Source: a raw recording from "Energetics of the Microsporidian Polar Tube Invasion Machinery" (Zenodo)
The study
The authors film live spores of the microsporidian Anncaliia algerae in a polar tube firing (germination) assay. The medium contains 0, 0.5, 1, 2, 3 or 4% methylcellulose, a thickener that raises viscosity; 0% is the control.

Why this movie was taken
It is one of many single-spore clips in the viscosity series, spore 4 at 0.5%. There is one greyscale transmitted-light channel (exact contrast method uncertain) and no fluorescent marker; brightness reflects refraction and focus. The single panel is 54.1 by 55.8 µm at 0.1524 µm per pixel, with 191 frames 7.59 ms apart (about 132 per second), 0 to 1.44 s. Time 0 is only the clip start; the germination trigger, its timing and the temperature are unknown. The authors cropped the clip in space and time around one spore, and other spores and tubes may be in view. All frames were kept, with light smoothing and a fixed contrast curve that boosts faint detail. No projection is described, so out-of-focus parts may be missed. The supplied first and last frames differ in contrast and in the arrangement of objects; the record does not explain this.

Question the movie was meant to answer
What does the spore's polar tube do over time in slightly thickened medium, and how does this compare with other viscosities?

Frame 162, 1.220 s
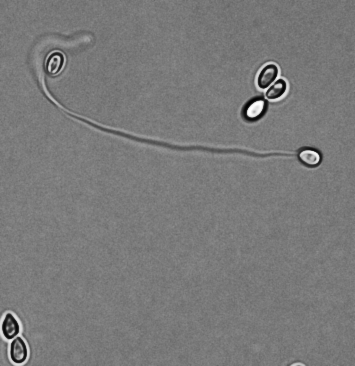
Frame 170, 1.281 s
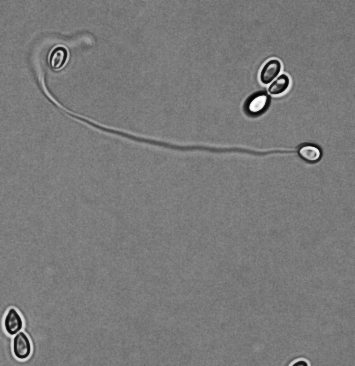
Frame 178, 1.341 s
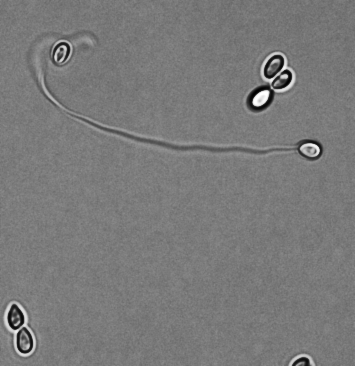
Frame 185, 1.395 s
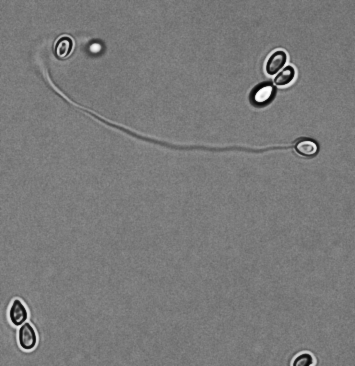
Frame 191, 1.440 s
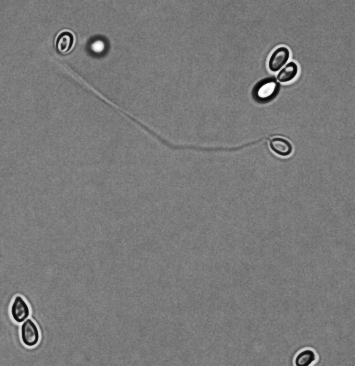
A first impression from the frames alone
The presumed sporoplasm appears too fast to have travelled a narrow tube at that moment, suggesting cargo was already packed near the tip. Seen: only a small bright point marks the tip at 1.357 s, yet one frame later (about 7.6 ms) a body about 2.8 µm across with its rim is there. It then widens only to 3.3 µm by 1.395 s and 3.9 µm by 1.440 s. Calculation: a 2.8 µm sphere holds about 11 µm³. Passing that in one frame through a lumen of about 0.1 µm would need a flow near 0.2 m/s, hundreds of times the fastest tip speed. A 3.9 µm sphere (about 31 µm³) would exceed a 5 by 3 µm spore (about 24 µm³), so the rim must be partly optical or the body takes up water after exit. Even the core of about 1.4 µm (about 1.4 µm³) would need roughly 20 mm/s. Inference: cargo waits in a dilated distal tube and leaves as a burst when the tip opens, then rounds up or swells. The slightly rounder blurred end near 1.22 s is weak support, because it did not progress.

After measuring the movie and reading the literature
Loaded parasite tube dims as cargo bursts out
In all five filmed parasite spores that released a round body (presumably the infectious cell content) from the tip of their ejected tube, the tube also faded as the body appeared, which fits cargo already spread along the tube rather than packed only at its tip, although the cargo itself was not labelled.

What could not be tested comes first: nothing is labelled, so neither the identity of the round body nor the position of cargo before release is seen. True volume and tube diameter are not measured either.

A microsporidian spore must pass its content through a tube far thinner than itself. In this clip the tube stalls, then a refractile body, presumably the sporoplasm, appears at its tip. One frame shows a faint point, the next a round body. Its rim measures 2.8 um, then 3.9 um ten frames later; its core grows from 1.33 to 1.76 um. The reader's numbers hold. But the body brightens over about eight frames, and the sudden jump occurs in only three of five releases; in two the body inflates gradually. A sixth spore never released.

The volume argument is weaker than it looks. The rim sphere would exceed a whole spore, so it is partly optical. The core, 1.2 um3, would need about 21 mm/s through a 100 nm tube in one frame. However, filled tubes are reported wider: to about 200 nm in related species and 600 nm in a review. At 500 nm only 6 um of tube would be enough, so speed alone does not exclude late flow from the spore.

The better test is the tube. In five of five releasing spores its contrast falls as the body appears. In the traced shafts the tip-side half loses 15-40%, and pieces near the tip lose 14-39%. The one non-releasing tube changes by 0 to -1% over windows of similar kind. Neighbouring objects keep their contrast within 1% in three of these five movies, so stage focus is not the cause there; in the other two the control varied by up to 13%. The spore-side half also dims in three of four traced shafts (11-34%), but hardly in Spore-11 (3%). This fits cargo spread along the tube and argues against a store only at the tip. Distal width shows no clear dilation. Fading by tube relaxation or tilt remains possible: a published caption notes that tube waves shrink as cargo emerges, and some single-segment profiles did not fall or partly recovered.

Pre-loading is not new. Labelled A. algerae nuclei enter during extension and pause in the tube in seven of seven movies. The source paper describes a mid-tube pause then abrupt expulsion, driven by buckling or bubbles, and a review already links the pause to the distal end. What is left as new is the label-free dimming timed to release in five spores. The observation is confirmed; pre-loading is likely (75%); packing in a dilated tip is unlikely (15%).

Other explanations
1. Late flow from the spore as sole cause (wall buckling or bubbles): about 20%; as driver of the discharge it is compatible. For: source paper predicts 1.0-2.1 um3 displaced and reports spore volume 8.78 to 5.52 um3, the order of the core volume (1.2-2.9 um3). Against as sole cause: 21 mm/s through 100 nm in one frame, versus about 0.27 mm/s for nuclei; but a tube widened to 500-600 nm removes most of this conflict, so speed alone does not exclude it.

2. Tube relaxes, tilts or leaves focus at release without emptying: about 30% as the main cause of the dimming. For: published captions say the waveform amplitude falls as cargo emerges; tubes later move in main, Spore-1 and Spore-7. Against: traced length is stable in Spore-14 and Spore-11, neighbours keep their contrast, and 5 of 5 change in the same direction.

3. Fast water uptake enlarges a small release: about 35% as an important contributor. For: growth continues after release; N. bombycis sporoplasms grow from 1.96 to 2.97 um, over minutes. Against: the first jump is far faster than that.

4. Optics only: almost certain for the oversized rim, about 5% for the whole event, which is also clear in better-focused Spore-14 and Spore-11.

5. Drifting particle: under 2%; bodies arise at tube tips in 5 spores.

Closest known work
Nearest: PMC7526891 (opened), A. algerae. Same: static phase 790 +/- 360 ms, round cargo at the tip, nuclei in the tube and pausing before expulsion in 7 of 7 movies, wave amplitude falls as cargo emerges. Differs: tracks nuclei, not bulk body growth or tube contrast.
PMC10942582 (opened in part, source): same pause and abrupt expulsion; differs: driver is buckling or bubbles, pause in mid-tube.
PMC10381864 (opened in part, review): says the tube widens from 100 to 600 nm during passage, and that an event at the distal end of the tube (the word is cut off in the excerpt, probably opening) may explain the pause, citing Frixione 1992, not opened. So waiting for the tip is already proposed.
PMC10931468 (opened): V. necatrix filled tubes over 120 nm, up to 190 nm, empty ones thinner; static images.
PMC10865828 (opened): N. bombycis empty 80-110 nm, filled 120-205 nm; membranes along the tube; sporoplasm enlarges.
PMC7021473 (search opening only): N. bombycis sporoplasm 3.64 um.
Left as new: label-free tube dimming timed to release, not found in what was read (searches 4, 29, 30, 33, 36, 39).

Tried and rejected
Went against the reading: distal width in Spore-11 0.65-0.93 um versus shaft 0.71-0.76 um, near the optical limit, no clear dilation. Growth over many frames instead of one. Spore-side dimming in 3 of 4 shafts, against a tip-only store. In Spore-11 a mid-shaft single-segment profile showed no fall (rms 13.4 to 13.5) and a lower one a slow rise (19.0 to 20.7) across release, while the distal profile fell from 21.5 to 13.3. In Spore-14 single-segment profiles partly recovered later (one 18 to 13, then 16). Spore-14 contrast also declined slowly before release in its tip-side half (40.5 to 34.9). The Spore-6 tip-side half drifted 50 to 41 to 46 over the whole clip without release, although flat over the short windows used in a check.

Rejected: calibrating the rim on a spore passing through focus, because segmentation was unstable; distal trace of Spore-14, because its coils overlap.

Processing: releases are separate raw frames with no projection. Tube contrast used a 3-frame running mean, which can smear onset by 1-2 frames but cannot make a lasting 20-40% fall. The authors' crop stops the main clip 10 frames after first appearance, and spores were clipped by the authors, so release frequency cannot be generalised. The asinh display compresses high contrast, so percentages are not optical mass.

